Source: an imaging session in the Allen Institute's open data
# Visual cortex keeps time with an hour of 8 Hz flicker, while one group of cells slips into half time

A light flashed at a mouse eight times a second for one hour, 28,800 flashes in all. A cortex might be expected to tire of this, or to pulse along in unison. The upper layers of this mouse's primary visual cortex did neither. Nearly two thirds of the neurons followed the flashes, each at its own moment in the cycle, and the population followed as strongly in the last minutes as in the first. The circuit also added a rhythm that the light did not contain. In short bouts, most of all during running, the cells that responded late in the cycle skipped every second flash, and a 4 Hz beat ran through the population.

## The circuit and the experiment

Signals from the retina pass through the thalamus and enter primary visual cortex mainly in layer 4 and the lower part of layer 3. From there they spread up through layer 2/3, where local excitation, inhibition and the animal's state reshape them. Flicker tests how much of the input's timing survives this journey. Electrical recordings in mice show that locking to fast flicker weakens at each stage, from thalamus to input layer to superficial layers (Schneider and colleagues, 2023, Cell Reports).

The animal was a six-month-old male, head-fixed and free to run on a disc, with no task. Its neurons, excitatory and inhibitory alike, made the fast calcium sensor jGCaMP8s, tethered to ribosomes to concentrate it in cell bodies. Two-photon imaging covered a column 400 µm wide at eight depths from 42 to 306 µm, which should span layer 1 to about the top of layer 4. It yielded 3,190 cells after likely duplicates were removed. Response sizes below are percentages of a cell's fluorescence before the flicker.

Ten minutes without flicker came first, then the hour of flicker, then six and a half minutes without. The stimulus log lists films, but the cells showed no repeatable response to one listed twenty times during the flicker: 0.6% passed a test that 1% pass by chance. The films were probably not visible, though whether the mouse was otherwise in darkness is unknown. The flicker is known from the session's name and from its light reaching the detector, on for 62.5 ms and off for 62.5 ms. That stray light, about a fifth as bright as a typical cell, was subtracted, and it served as a clock good to better than a millisecond. Each cell was sampled only 9.5 times a second, but the samples fell at every point of the cycle over the hour, so its average cycle is known in fine detail.

All measurements come from this one session. The proposed mechanisms are interpretations.

## Most cells follow, and the deeper ones follow best

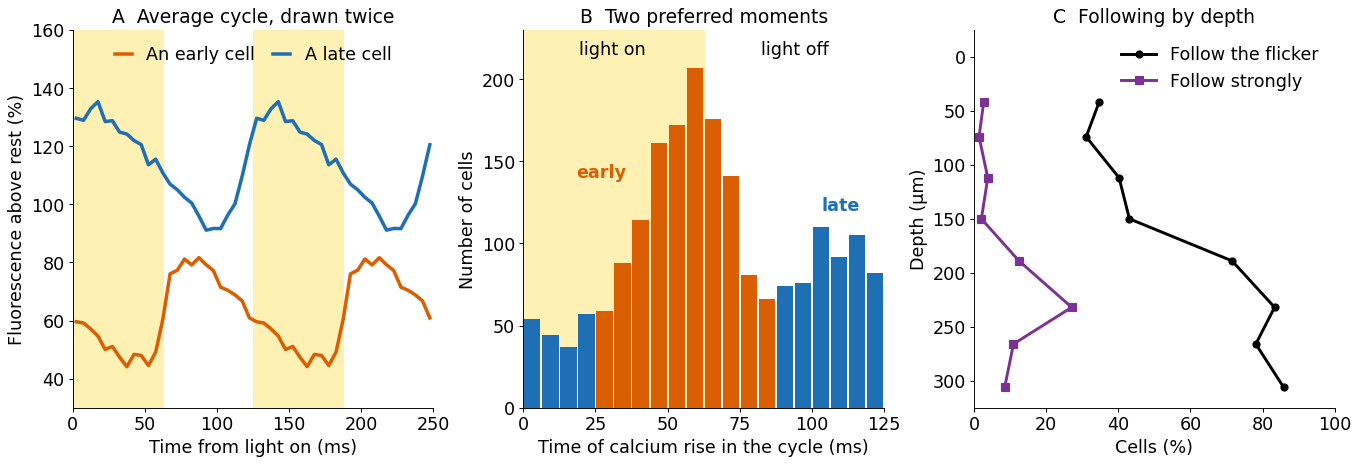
Of the 3,190 cells, 1,996 (63%) carried a reliable 8 Hz ripple in their calcium. Only two cells passed the same test before the flicker and five after it. The ripple was usually small, a median swing of 2% either side of the mean. In 312 strong followers, a tenth of the population, it exceeded 5%, and that tenth held 73% of all the 8 Hz power.

The strongest cells traced a sawtooth (panel A). Calcium rose in about 18 ms and decayed through the rest of the cycle, which implies that their spikes fell within a narrow window. Stray light cannot explain this, because it made a square wave with the same timing everywhere, whereas neighbouring cells rose at different moments. Nor can the glow of surrounding tissue: with all of it subtracted, 61% of cells still followed.

Depth mattered greatly (panel C). Between 42 and 150 µm, 38% of cells followed. Between 189 and 306 µm, 80% did. Strong followers made up 2.5% of the upper cells, peaked at 27% at 232 µm, and fell back to 9% at 306 µm. The upper and lower planes were imaged with different beams and the lower cells were brighter, which could exaggerate the step. Among cells of similar brightness, however, the contrast remained 41% against 77%.

A likely reason is distance from the thalamic input. The upper cells seemed to receive a weaker and somewhat blurred copy of the rhythm, though not a later one. Only 4% of them brightened by more than 20% under flicker, against 13% of lower cells, and their ripple was a third smaller for a given brightening. The peak at 232 µm may mark a band rich in thalamic terminals, though no layer boundaries were measured here.

## Cells divide the cycle between two moments

The followers did not fire together (panel B). Their calcium rose at all points of the 125 ms cycle, with a large cluster around 57 ms after the light came on and a smaller one around 112 ms. Divided at the troughs between the clusters, 63% were early cells and 37% late cells. A cell's moment was a precise trait, agreeing to a median of 2 ms between alternate minutes. Because the cells took turns, their ripples largely cancelled, and the summed signal kept only 29% of the size it would have had in unison.

The late cluster comes about 50 ms after the light goes off. The simplest reading is that early cells are driven by brightening and late cells by dimming, through the retina's ON and OFF pathways, with similar delays. The very first flash agrees among well-driven cells, those with a ripple above 3%. About 50 ms after it began, the early cells sampled at that instant had risen by 22% and the late cells by 1%. The late cells rose clearly at about 130 ms. That is a single trial, and one flicker rate cannot separate an OFF response from a slow ON response or a rebound from inhibition. Few cells treated both edges alike: only 2% had a reliable 16 Hz ripple larger than their 8 Hz one.

Mouse visual cortex has been reported to contain ON and OFF domains (Tring and colleagues, 2022, Nature Communications), but timing here was almost completely intermingled. Close neighbours differed by 29.2 ms on average and random pairs by 29.7 ms. The clearest spatial order was a gentle slope, with early cells rising about 10 ms later on one side of the field than on the other.

Cells with the same timing were already weakly correlated before the first flash. Among well-driven cells in different planes, with the effect of running removed, pairs that would later share a moment had a correlation of 0.016. Pairs that would take opposite moments had 0.003. Both values are small, but the trend exceeded every shuffle. After the flicker it was weaker, at 0.009 against 0.006. The flicker therefore seems to reveal existing groups that share inputs or connections, with no sign of binding them more tightly.

## The late cells slip into half time

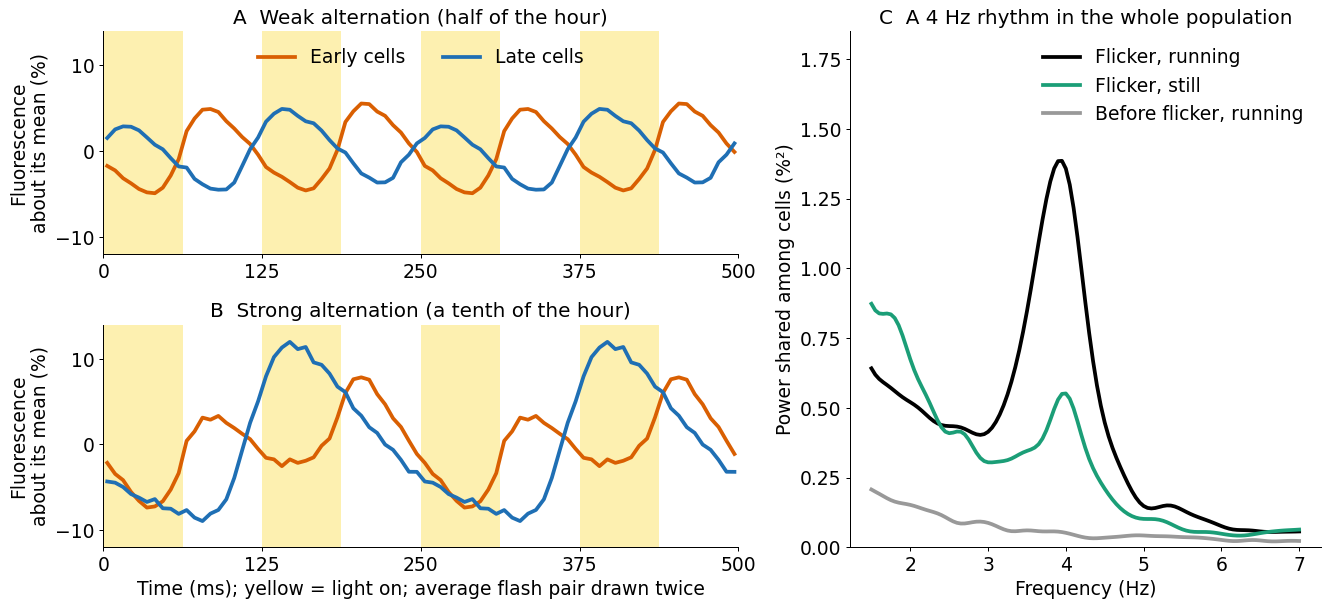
For half of the hour, well-driven cells of both groups answered successive flashes almost equally (panel A). In the tenth of the hour with the strongest alternation, the late cells rose by 20% after one flash and not at all after the next (panel B). The early cells as a group still rose by 12% after both, riding on a slower swell. Across the whole population the alternation formed a distinct peak at 4 Hz (panel C). During running, the shared power at that frequency was 25 times its level before the flicker, and about three times the power at slightly lower frequencies. The peak vanished when the flicker ended.

Some 58% of all cells shared in the 4 Hz swings, or 45% with all surrounding glow subtracted, against 0.3% in the shorter periods without flicker. They included 86% of late cells, 71% of early cells, and even 29% of the cells that did not follow at 8 Hz. Of the participating cells, 99% rose and fell with the rest. Part of this was a general coupling under flicker, since 39% of cells also swung together at 2.5 Hz, where there was no peak.

The alternation was tied to the timing of the flashes but had no lasting preference for odd or even ones, choosing them about equally often. The circuit usually forgot its choice within a second or two, so an average over the hour erases the rhythm entirely. A particularly strong bout came in the first 13 seconds of flicker, when 4 Hz power was about five times its later running level and the mouse slowed from 24 to 11 cm/s.

After those opening seconds the rhythm favoured running, with two and a half times the power it had in stillness. Footfalls are an obvious rival explanation, but a poor one. The mouse ran just as fast before the flicker without producing the peak. The peak stayed at 3.9 to 4.0 Hz from slow to fast running, and the disc's own 4 Hz motion accounted for only about 1% of it. The background of the top plane, where stray light weighed most, had no such peak.

This looks like period doubling, in which a large response leaves a circuit unable to answer the next flash fully, and the resulting rest permits another large response. Such behaviour is known in the retina (Crevier and Meister, 1998, Journal of Neurophysiology). Mouse visual cortex also has a 3 to 5 Hz rhythm of its own, which visual stimuli can trigger and which involves the thalamus (Einstein and colleagues, 2017, Journal of Neuroscience; Nestvogel and McCormick, 2022, Neuron). One guess is that 8 Hz flicker pushes this loop at twice its natural rate. Against that, the spontaneous rhythm vanishes when mice move (Senzai and colleagues, 2019, Neuron), whereas this one grew. These data cannot say whether the alternation starts in the eye, the thalamus or the cortex.

## Flicker redistributes activity, and leaves some cells out

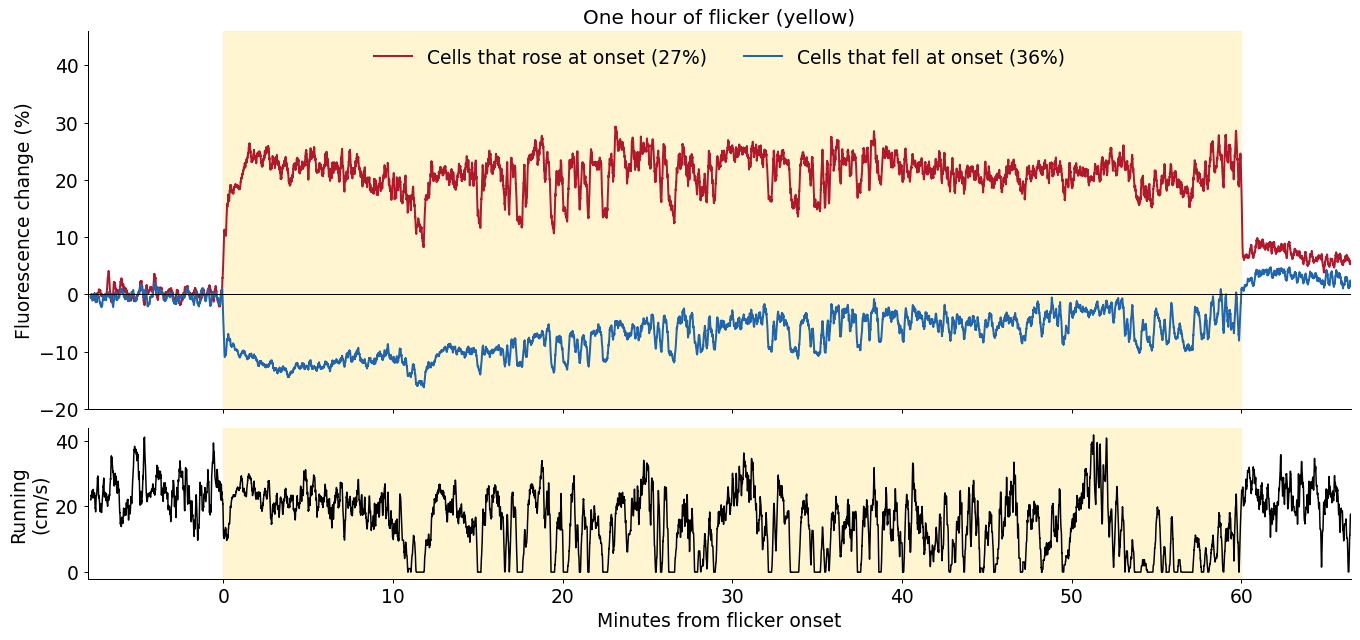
Flicker hardly changed the total amount of activity at first. Comparing running with running, average fluorescence in the first five minutes rose by less than 2%. Beneath that average, 27% of cells rose, by a median of 15%, and 36% fell, by a median of 10%. Between two periods before the flicker, only 10% rose and 4% fell. Three quarters of the strong followers were excited at both ends of the hour, and none was consistently suppressed. Suppressed cells were not deaf to the rhythm, since 58% of those that fell at onset still followed it. Well-driven cells probably recruit inhibition that holds their neighbours down.

The balance shifted with time. At the end of the hour, 36% of cells were more active than just after the flicker and 23% were less active. Only 18% of cells were reliably excited at both onset and offset, and 14% reliably suppressed, while 9% changed sign. Suppression seems to weaken, although much of the blue curve's climb may be drift: cells unaffected at onset also brightened by about 6% and stayed bright afterwards.

Some 28% of cells neither followed the light nor changed their level consistently. They made up 51% of the upper planes and 12% of the lower ones. Many were plainly active: 47% changed with running and a quarter joined the 4 Hz rhythm. Only 12% of all cells showed none of these signs. The unresponsive cells were dimmer, so some weak responses were probably missed. Others may need edges or motion, which a flashing light does little to supply.

## Running turns up the response but barely moves its timing

The mouse ran for 93% of the time before the flicker and in its first ten minutes, 45% in its last ten minutes, and 80% afterwards. Its pauses appear in the figure above as dips shared by excited and suppressed cells. Running raised the mean level of 49% of cells and lowered that of 10%.

In the 665 well-driven cells, running enlarged the ripple by a median of 28%. The gain was 53% in the upper planes and 24% in the lower ones, so the more superficial followers owed more to the animal's state. The population's ripple was larger during running in all ten five-minute periods that allowed a comparison, though a third of the individual cells went the other way. Timing advanced by a median of only 1 ms.

The boost appeared to need the flicker. During it, the population was about 4% brighter in running than in brief pauses. Without flicker it was no brighter, although only a minute or so of pauses was available. This fits the finding that locomotion raises visual responses in excitatory cells while affecting them little in darkness (Pakan and colleagues, 2016, eLife). Running probably brings cells closer to threshold, so that the same timed input yields more spikes. No pupil record was available, so movement and arousal cannot be separated.

## The response does not fade, but it drifts

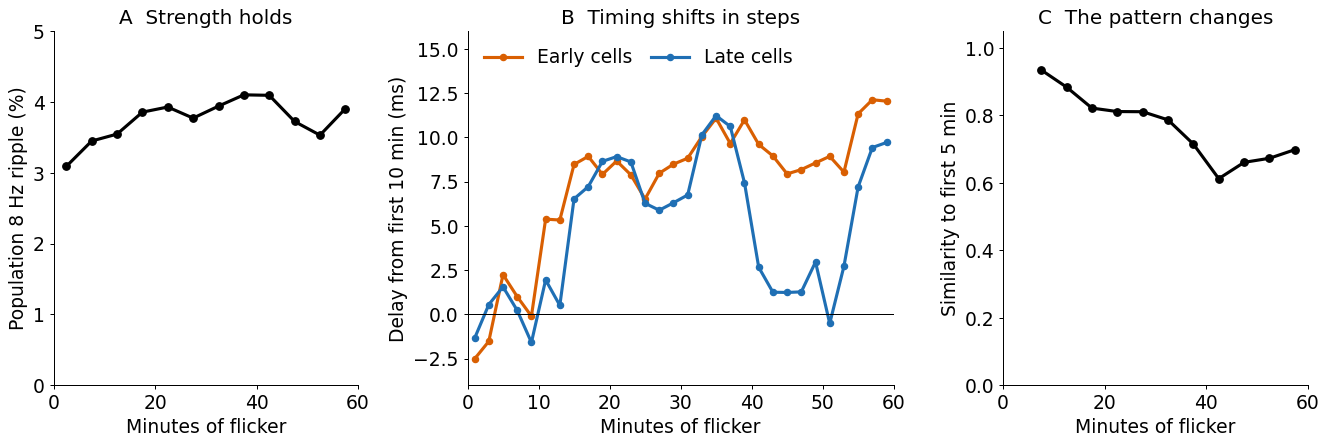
With only running periods compared, the population's ripple, taken as a root mean square over all cells, was 3.4% in the first ten minutes and 3.8% in the last ten (panel A). The stray light also grew by roughly 8%, so the small increase may not be biological. There was no sign of overall fatigue.

Timing did change, while the flashes held steady to within a millisecond (panel B). Both groups fell behind between minutes 10 and 16, around the time of the mouse's first long pauses. From then until minute 40, well-driven early cells lagged by a median of 9 ms and late cells by 8 ms. The early cells ended the hour 12 ms later than they began, or 11 ms with running speed matched, and 91% of them shifted in that direction. The late cells abruptly returned to within 2 ms of their original timing from minute 41 to 53, then ended about 9 ms behind.

The work also passed between cells (panel C). The pattern of ripple sizes and timings had a similarity of 0.93 between adjacent five-minute periods, where 1 means identical after allowing for noise and any shared delay. Between the first and last periods it was 0.68. Among cells that followed strongly at either end of the hour, 28% more than doubled their ripple and 12% lost more than half. Noise alone produced 3% and 4%. The focal planes moved by no more than 1.5 µm, too little to exchange one cell for another.

Adaptation in the retina or plasticity in the cortex could contribute. But delays that arrive in steps, and can reverse within a few minutes, look more like changes of state. Shifts in arousal, pupil size, eyelid position or gaze are the simpler candidates.

## The beat stops with the light, and the best followers grow quieter

An hour of driving left no detectable 8 Hz echo. From a quarter of a second to about one second after the flicker ended, the ripple of the well-driven cells was no larger than noise, which could have hidden at most about a quarter of its former size. The circuit had been following the flashes and did not sustain their beat.

A slower trace did remain. The strong followers' ongoing calcium fluctuations were a median of 0.71 times their size before the flicker, whereas those of non-followers were 1.10 times. Two periods before the flicker gave about 0.95 for both groups, and the gap persisted among cells matched for earlier activity. The strong followers recovered partway, from 0.59 in the first two minutes to 0.77 in the last two, but the non-followers' fluctuations grew over the same minutes and the gap narrowed little.

An hour of repeated firing may have lowered these cells' excitability or depressed their inputs, or an eye adapted to the flashes may simply have sent them less. The effect was not universal: about a third of strong followers became more active, and cells with a large rise in mean level showed a weaker decline, to 0.89. Suppressed cells showed no reliable rebound. With no flicker-free control session, the quieting is best read as a probable after-effect that lasts at least six minutes.

